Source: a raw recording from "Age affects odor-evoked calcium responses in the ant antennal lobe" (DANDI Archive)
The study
The authors image calcium in the antennal lobe of living clonal raider ants (Ooceraea biroi) given one of five general odorants, two alarm pheromones or paraffin oil solvent, to ask whether odour coding differs between nurse-like ants (about two weeks old) and forager-like ants (about two months old).

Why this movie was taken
It is one of many recordings across ages, odours and concentrations (3% or 48%), not chosen for what it shows. A 60-day-old worker received 48% isopropanol, triggered from 2.4 to 7.4 s. GCaMP6s, in Orco-positive olfactory sensory neurons, reports calcium in their axons in the glomeruli. Right lobe; up is lateral, right is anterior (the picture may be rotated or mirrored). Top row: mean of 4 planes 25-70 µm deep; bottom: 4 planes 85-130 µm deep; other glomeruli are missed. Left: fluorescence, contrast set per row. Right: dF/F against the first 3 volumes (dark grey none, brighter a rise, black -25%), smoothed. Two-photon, 40 volumes 1.21 s apart, 0-47.18 s; 0.385 µm per pixel. Planes were aligned in x and y only: depth shifts can cause flicker or lobe-wide mottling, and bleaching slow dimming.

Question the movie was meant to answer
Does calcium in the antennal lobe change around the isopropanol stimulus in this older ant, and if so where, when and in which direction?

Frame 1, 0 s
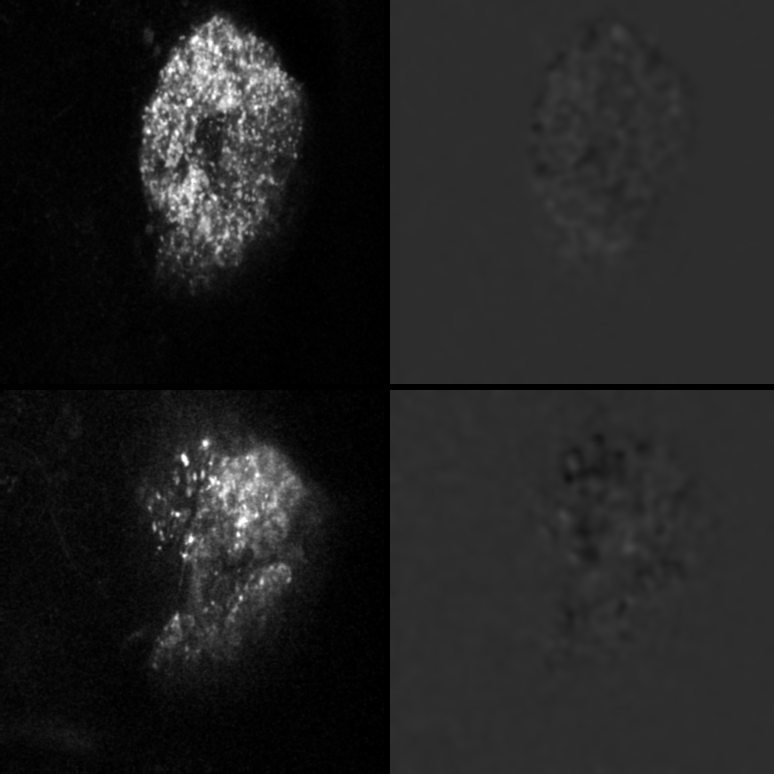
The olfactory sensory neurons in this ant's antenna carry odour information to the antennal lobe, where their axons end in glomeruli. In insects generally, each neuron usually pairs one tuned odorant receptor with the co-receptor Orco. Odour binding opens this cation channel, the neuron fires, and calcium enters its terminals to drive transmitter release onto projection neurons and local interneurons. Neurons sharing a receptor generally converge on one glomerulus, so an odour becomes a spatial pattern; clonal raider ants have about 500 glomeruli. GCaMP6s sits only in the Orco-positive axons, so this movie reports the lobe's input, not its output. The test is which of the sampled glomeruli, if any, 48% isopropanol recruits or suppresses in a forager-aged worker.

The lobe is now at rest, 2.4 s before odour. Densely speckled terminals fill the shallow neuropil around a dim centre, probably where few sensory axons end. Deeper down, terminals fill a broad lateral territory and weaker medial ones, while bright puncta at the posterior-lateral side are probably axon bundles cut across. Their brightness mixes indicator abundance with resting calcium, so it does not show firing. dF/F is nearly flat, with only fine mottling and no glomerulus-shaped change, as expected within the baseline itself.

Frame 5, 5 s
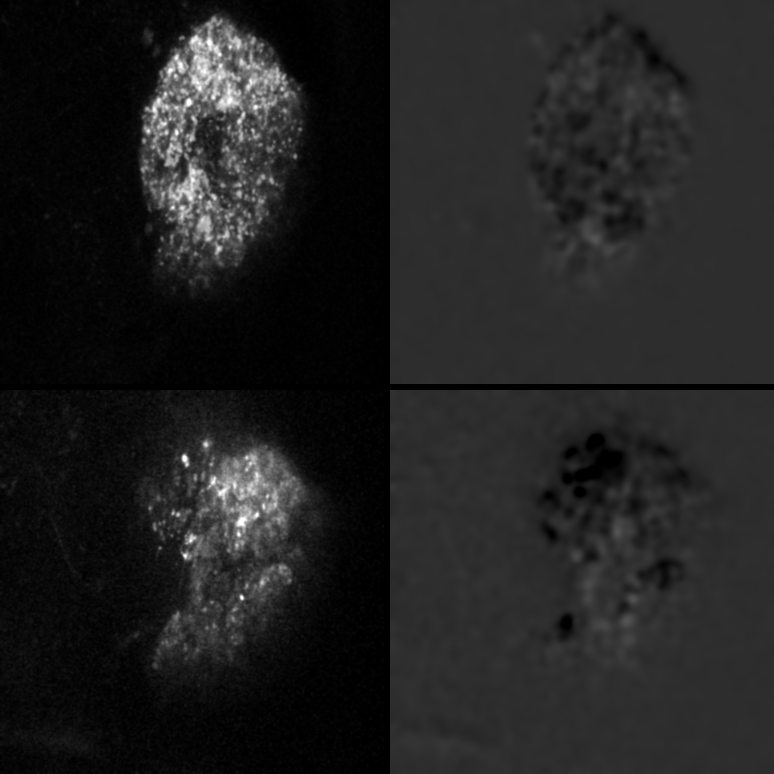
Isopropanol has been on for about 2.4 s by the trigger, yet no sampled glomerulus shows a clear calcium rise. The shallow terminals show only fine mottling, with small gains and losses side by side, beginning in the first volume after onset and rearranging in the next. The deep layer changes abruptly in this last volume: the probable axon bundles at the posterior-lateral side lose signal, to -25% or more in places, with smaller losses among the medial terminals and one compact loss at the deep posterior-medial edge.

Falling calcium from odour-suppressed firing could produce such a drop, but the brain probably shifted in depth, carrying bundles partly out of the imaged planes. The losses follow individual puncta rather than glomeruli, the puncta pattern itself changes, and a few puncta among the medial terminals brighten at the same moment. If the ant moved on sensing the odour or airflow, that would cause such a shift, but this is a guess. A lasting, glomerulus-shaped change would be better evidence of odour coding.

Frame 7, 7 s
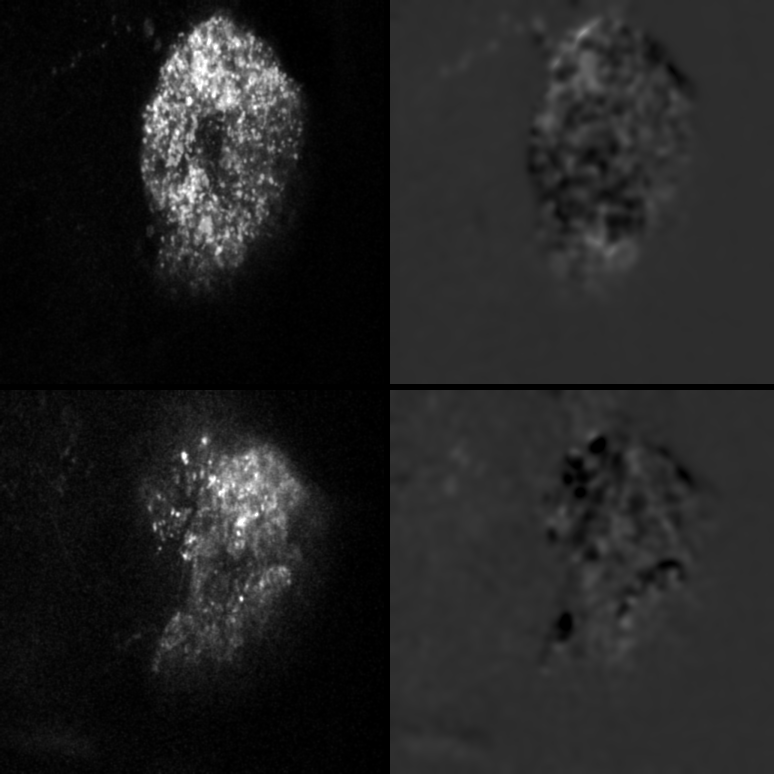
The lobe keeps moving near the end of the odour pulse, but within that movement one shallow group of terminals brightens in a glomerulus-like way. At about 6 s the shallow terminals break into coarse patches of gain and loss throughout the neuropil and along its edge, then partly settle by 7 s. Amid this, a patch about 20 µm across in the posterior-lateral part of the shallow lobe rises by nearly 20% and, unlike most of the mottling, keeps that level when the tissue settles. Odour-driven calcium entry into one or a few glomeruli is plausible. A brighter glomerulus carried into the planes could look similar, because its sharp outline is clearest when the lobe is most displaced.

Deeper, the posterior-lateral bundles remain low at 6 s and partly recover by 7 s, while losses near the medial terminals persist. A faint beaded process, perhaps a stray neurite or trachea, also comes into view outside the lobe's posterior-lateral edge; odour-driven firing should not redraw anatomy, so a depth shift is certainly part of the picture.

Terminals at the medial end of the shallow neuropil also stay modestly raised from 5 to 7 s, but those immediately lateral lose signal, so displacement may explain both.

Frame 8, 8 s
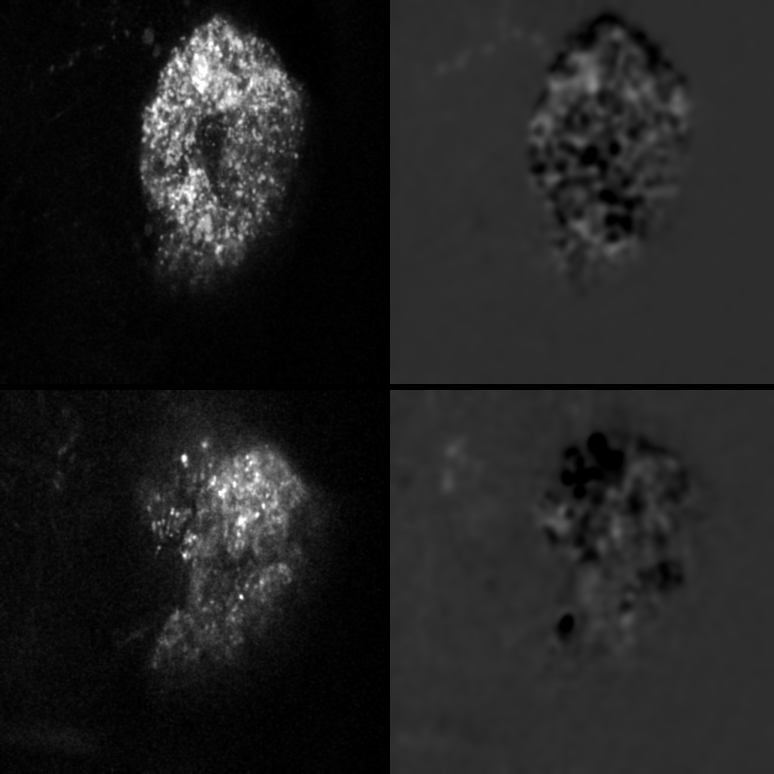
The odour pulse has just ended by the trigger, and the shallow posterior-lateral patch of terminals reaches about +24%, its brightest so far, which keeps a modest calcium response possible. The lobe moves again at the same time, and the patch's outline sharpens with the displacement, so part of this further gain is probably a bright glomerulus moving into the planes. Along the rest of the lateral rim terminals lose signal while patches just inside gain, as if the curved edge of the neuropil had slipped out of the imaged planes. Receptor-specific suppression should darken individual glomeruli rather than trace the lobe's outline. Scattered losses also deepen around the dim centre and toward the anterior-medial side.

Deeper, the partial recovery of the posterior-lateral bundles reverses, and their separate losses merge into a larger patch. The stray process beyond the lobe stays visible, so the tissue has not returned to its starting depth.

The raised patch at the medial end of the shallow neuropil has shrunk and dimmed, which weakens the case for a recruited glomerulus there.

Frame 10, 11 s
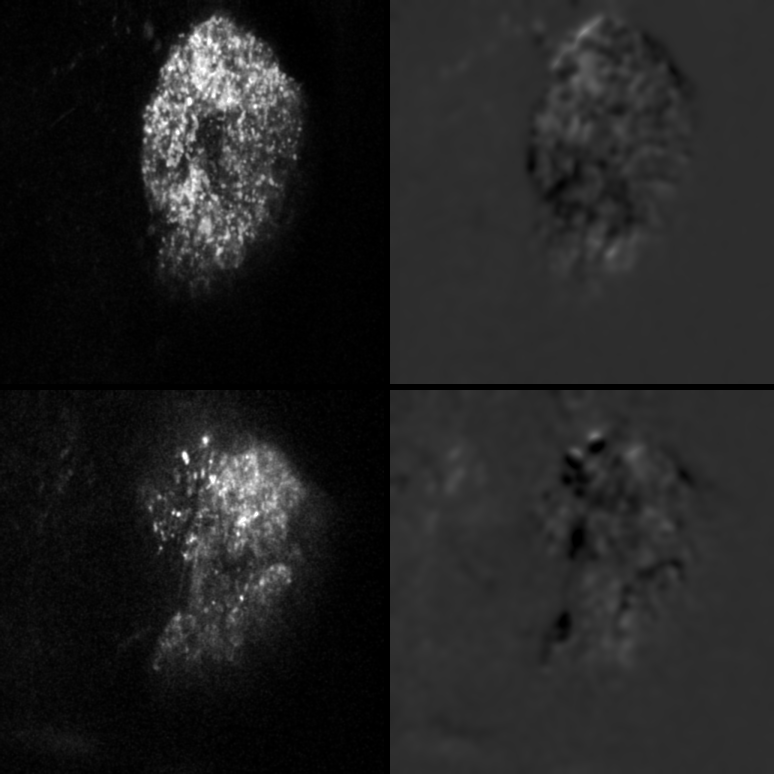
The brain moves back most of the way toward its resting position about 4 s after odour offset by the trigger, and this calmer view leaves the shallow posterior-lateral terminals still about 15% above baseline. The patch persists while its outline blurs, so displacement alone explains it less well, and weak calcium entry outlasting the odour becomes a fair reading. Slow clearance of odour from the antenna or of calcium from the terminals could keep it raised, but this is a guess.

The other shallow terminals keep their coarse gains and losses through 10 s, then most fade together within one volume by 11 s. Many independently tuned neurons would hardly recover in such close step, so this supports tissue movement over widespread suppression. Besides the patch, what remains is mainly a brightened posterior-lateral rim and a darkened anterior-lateral rim, as if the lobe now sits slightly displaced sideways.

Deeper, the posterior-lateral bundles regain much of their signal, and bright edges now flank their remaining dark spots, another sign of displacement. Losses persist or appear along the posterior-medial side. The medial end of the shallow neuropil is still modestly raised, but its streaked texture leaves it unresolved.

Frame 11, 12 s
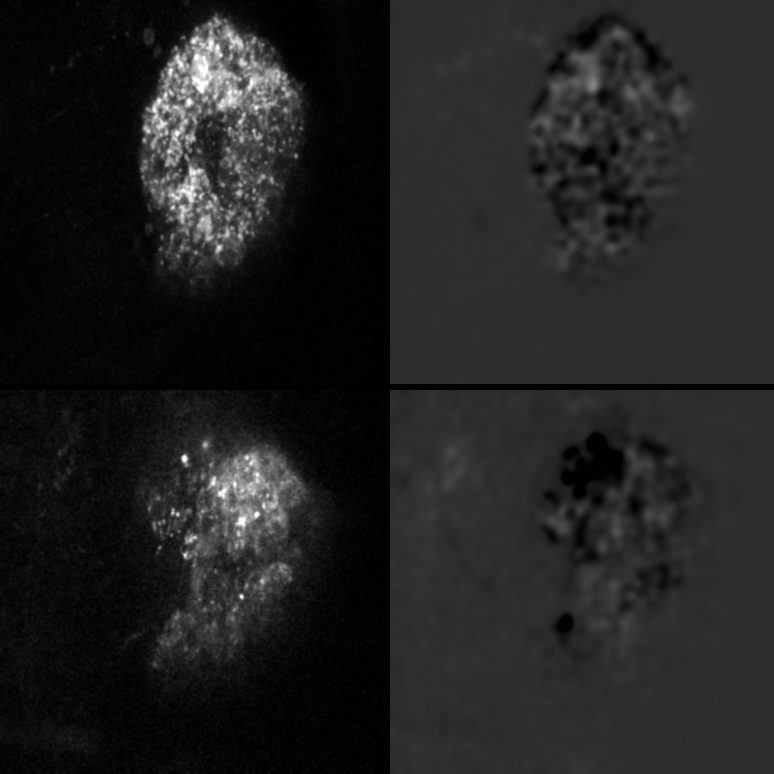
The brain slips out of its resting position again within a single volume, now about 5 s after odour offset by the trigger, so the return seen at 11 s did not last. The shallow posterior-lateral patch of terminals rises again to about +21% with a sharper outline. Its repeated brightening with this posture means movement adds to its signal, even if some calcium entry lies beneath.

Shallow terminals again lose signal along the lateral rim while patches just inside gain, much as at 8 s. Deeper, many posterior-lateral bundles dim and their losses merge into one patch, while different puncta brighten in the neighbouring lateral territory. Different anatomy entering the planes fits a depth shift better than suppressed firing.

The posture recurs without odour, so it need not be a response to it; muscle contraction or haemolymph pumping could move the brain, but this is a guess.

The raised medial end of the shallow neuropil breaks up as the tissue moves, as at 8 s, which weakens the case for calcium entry there.

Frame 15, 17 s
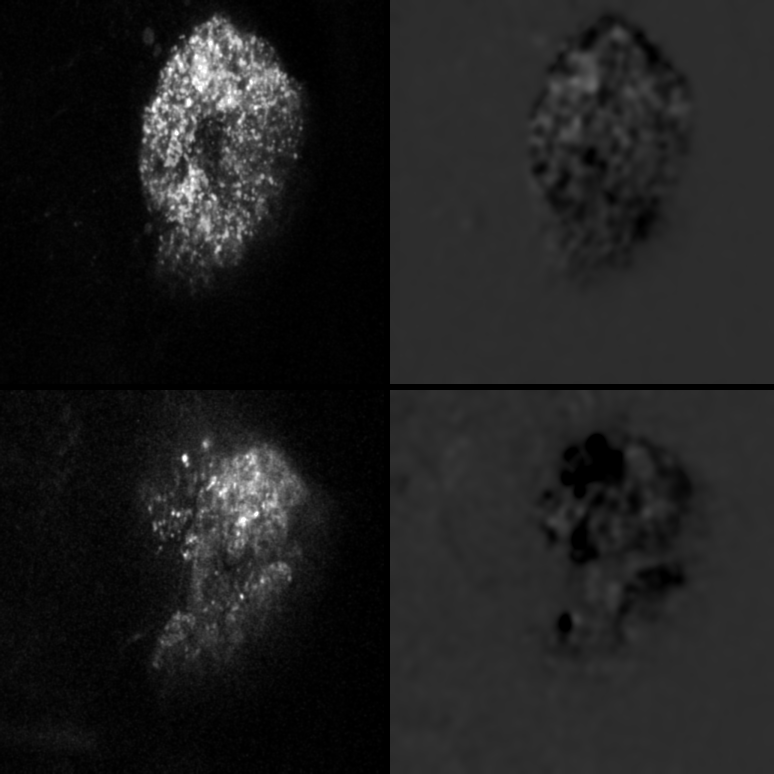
The lobe keeps shifting about 10 s after odour offset by the trigger, while the shallow posterior-lateral terminals decline from about +21% at 13 s to about +15% and hold there from 15 to 17 s. The level changes little as the tissue slips and settles, which suits slowly fading calcium, but the lobe has not regained its starting depth, so a displaced bright glomerulus remains possible.

The tissue holds its 12 s posture through 13 s. At 15 s the shallow lobe slips sideways: its posterior rim darkens while terminals at the medial end brighten, and by 16 s this largely reverses. The medial terminals then fall to about baseline or slightly below by 17 s, which makes a recruited glomerulus there unlikely.

Deeper, losses ease at 15 to 16 s, then return at 17 s in the posterior-lateral bundles and along an elongated anterior patch. Rounded compartments, probably glomeruli, now stand out more clearly at the medial end, while the stray process fades, so the planes probably cut the lobe at yet another depth.

The anterior deep loss and a darkening patch at the shallow anterior-medial edge are more coherent than mottling. Delayed suppression is possible, but the simultaneous anatomical change favours displacement.

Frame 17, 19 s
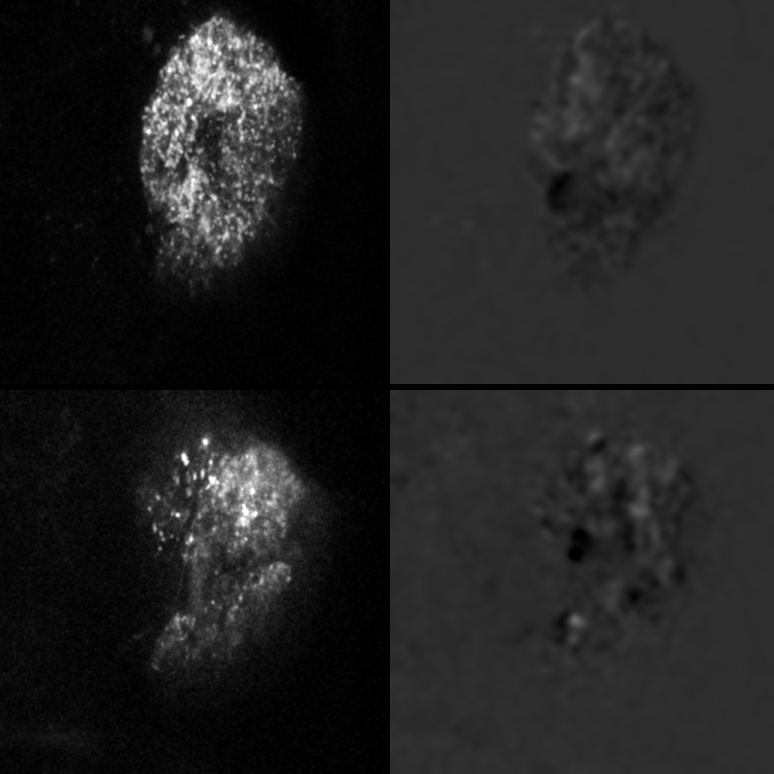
The brain returns close to its resting position about 12 s after odour offset by the trigger, and as it does so the shallow posterior-lateral terminals fall from about +15% at 18 s to +7%. A fading odour response would fall, but the step coincides with the tissue's return, so part of the earlier gain was probably displacement. The tissue largely holds its shifted posture at 18 s. By 19 s the shallow mottling and dark lateral rim clear, and the deep posterior-lateral bundles reappear bright. The anterior deep and shallow anterior-medial losses also mostly vanish, making the delayed suppression considered at 17 s unlikely there.

A compact, rounded loss of about 11% now stands out at the posterior-medial edge of the shallow neuropil. It did not start here: the same terminals had already drifted down by roughly 7 to 11% since about 10 s, hidden in the mottling. Their pattern of puncta still matches the resting one, so axons of one glomerulus may be firing less, perhaps through a tonically active receptor being inhibited or an after-effect of earlier excitation. Local tissue distortion remains possible.

Deeper, two dark spots remain on the posterior side, while a gain paired with a loss at the medial end suggests residual displacement.

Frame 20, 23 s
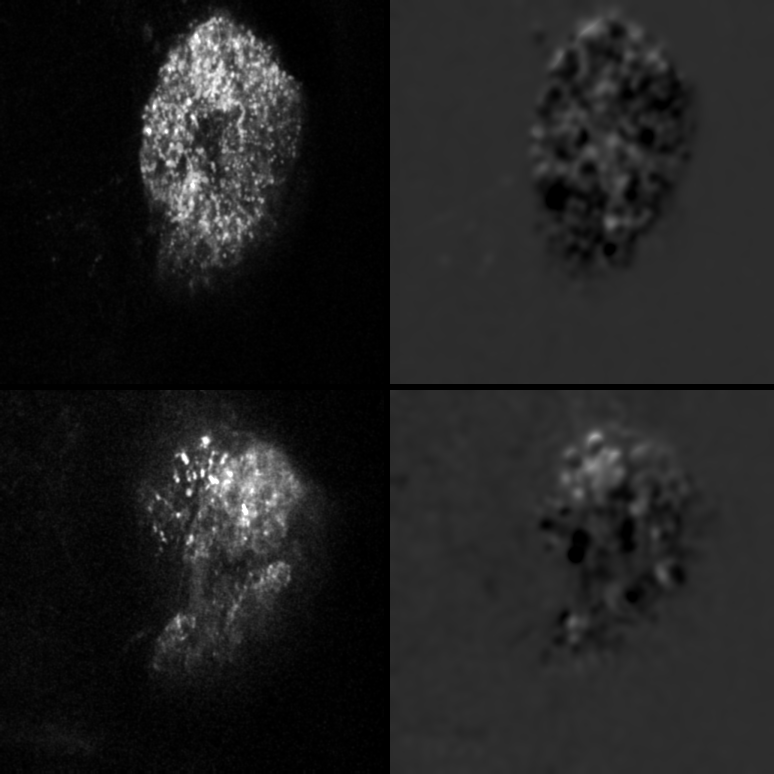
The brain drifts away from rest again about 16 s after odour offset by the trigger, this time building over several volumes rather than in one step. The shallow terminals are still fairly calm at 21 s, but their mottling coarsens through 23 s and the medial neuropil dims. Deeper, the posterior-lateral axon bundles now rise above baseline, most clearly at 23 s. Late calcium entry could do that, but additional bundle profiles appear and the medial compartments look smoother, so more axons have probably moved into the planes. Since earlier shifts dimmed these bundles, the tissue may now be displaced in another direction.

The rounded posterior-medial loss in the shallow layer persists and deepens steadily, from about 11% at 19 s to 16% by 23 s, including at the calmer 21 s. That modestly supports suppressed firing there. However, the compact deep posterior losses persist too, so terminals displaced from their baseline position remain at least as likely. The shallow posterior-lateral patch that had been raised since 6 s reaches baseline by 22 s, and no other glomerulus shows a convincing rise.

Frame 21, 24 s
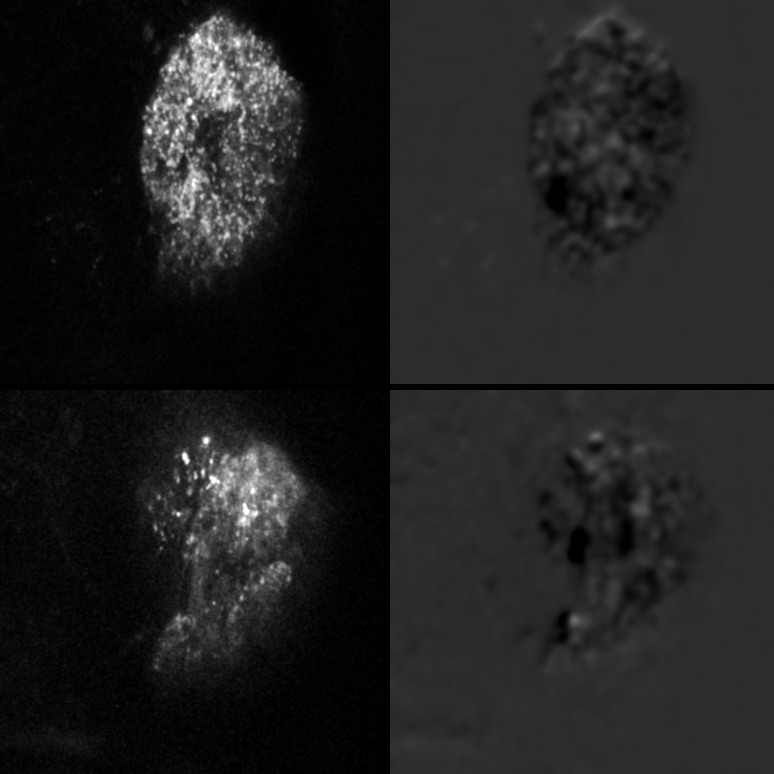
The brain snaps back toward rest within one volume, about 17 s after odour offset by the trigger, and the late rise in the deep posterior-lateral axon bundles largely disappears. GCaMP6s could lose much of a calcium signal in about a second, but here fewer bundle profiles remain in the planes, the medial compartments look beaded again, and the shallow mottling fades at the same moment. That supports the earlier reading that extra axons had moved into view rather than fired.

The rounded posterior-medial loss in the shallow layer stays dark as its surroundings calm, so passing motion alone does not explain it. Lasting suppression of one glomerulus's axons remains possible. However, the deep posterior losses also hold their shape, and a gain still sits beside a loss at the deep medial end, so the lobe has probably not returned exactly to its starting position. No sampled glomerulus shows a convincing calcium rise.

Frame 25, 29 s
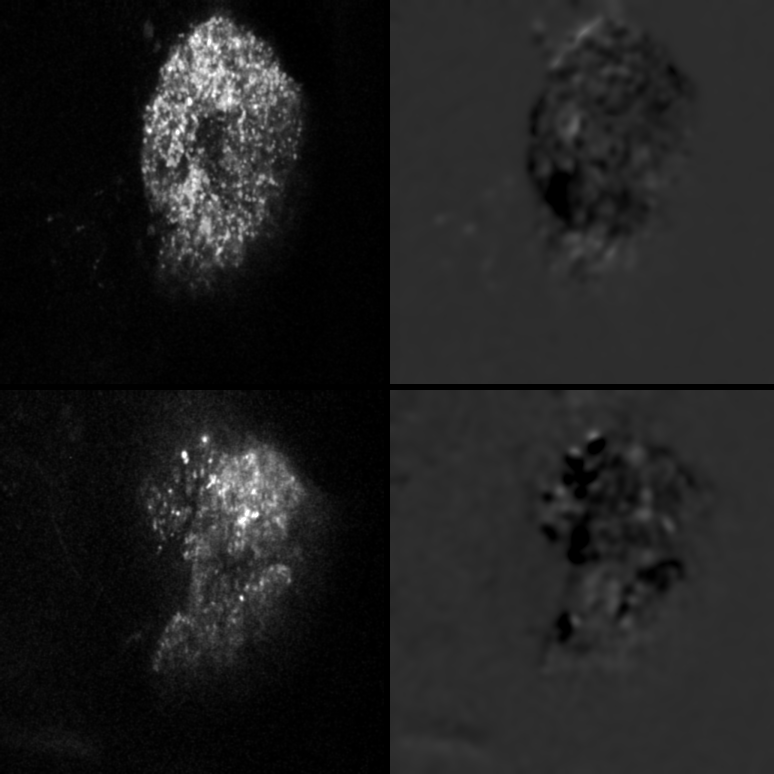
The brain swings through two further displacements, about 18 to 22 s after odour offset by the trigger, and no sampled glomerulus shows a calcium rise. At 27 s the shallow terminals become coarsely mottled while the deep posterior-lateral axon bundles brighten modestly, a weaker version of the 23 s posture. By 28 s the bundles begin to dim and the deep anterior-lateral rim darkens. At 29 s the bundles fall sharply, a curved loss strengthens along the deep anterior-medial compartment, and the shallow mottling fades.

This returns the lobe to nearly the arrangement it had at 11 s, which makes a useful comparison. The shallow posterior-lateral terminals, about 15% above baseline then, now sit at baseline although the same puncta lie in the planes. Slight lobe-wide dimming accounts for part of that difference but not all, so displacement does not explain all of the earlier gain, and some of it was probably calcium entry.

The rounded posterior-medial loss in the shallow layer stays dark throughout, near 20%, and is clearly deeper than in the matching view at 11 s, which favours real dimming there. At 29 s it also elongates along the lobe's edge as the posterior rim darkens and the medial end brightens, so motion still shapes part of it.

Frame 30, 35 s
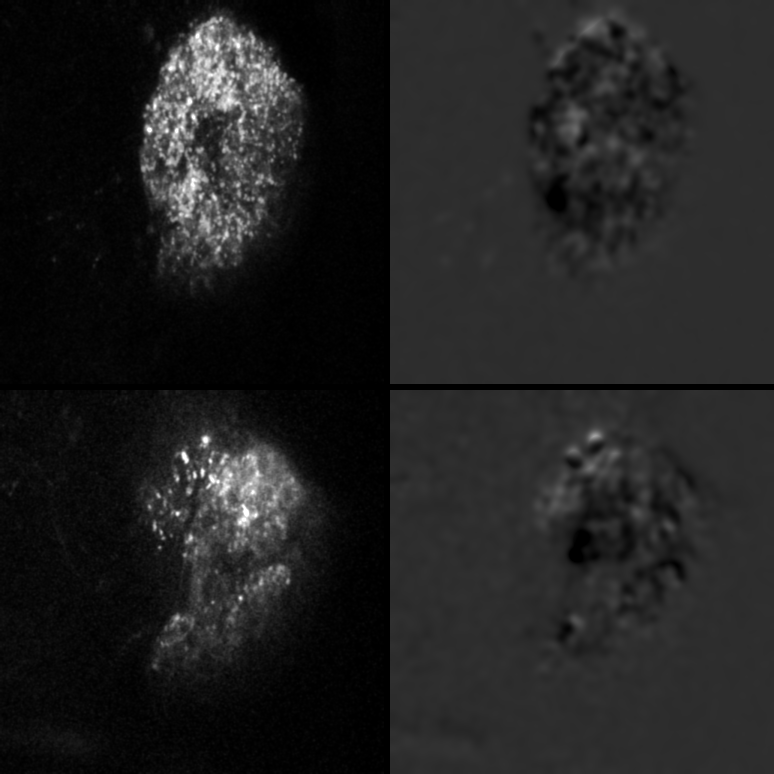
The brain holds its displaced posture for about five seconds, then jumps to another within one volume at 35 s, about 28 s after odour offset by the trigger. From 29 to 34 s the deep posterior-lateral axon bundles stay low, deepening at 30 s and easing slightly at 31 s. Shallow terminals at the medial end brighten and fade beside a loss just lateral to them, as displacement would produce. At 35 s the bundles reappear, some above baseline, the curved anterior-medial loss shrinks, and a ring-like outline, probably a glomerulus's rim, sharpens at the deep medial end. Reappearing anatomy favours movement over renewed firing.

The shallow posterior-medial loss survives both postures at about 15 to 20% and becomes compact again at 35 s. That keeps lasting suppression of one glomerulus's axons possible, but a deep posterior loss persists equally well, so incomplete return to the baseline position could explain both.

A compact gain posterior to the shallow dim centre strengthens to nearly 20% by 33 to 35 s and survives the jump. It resembles a single glomerulus, so spontaneous calcium entry there is possible, but it comes too late to assign to isopropanol.

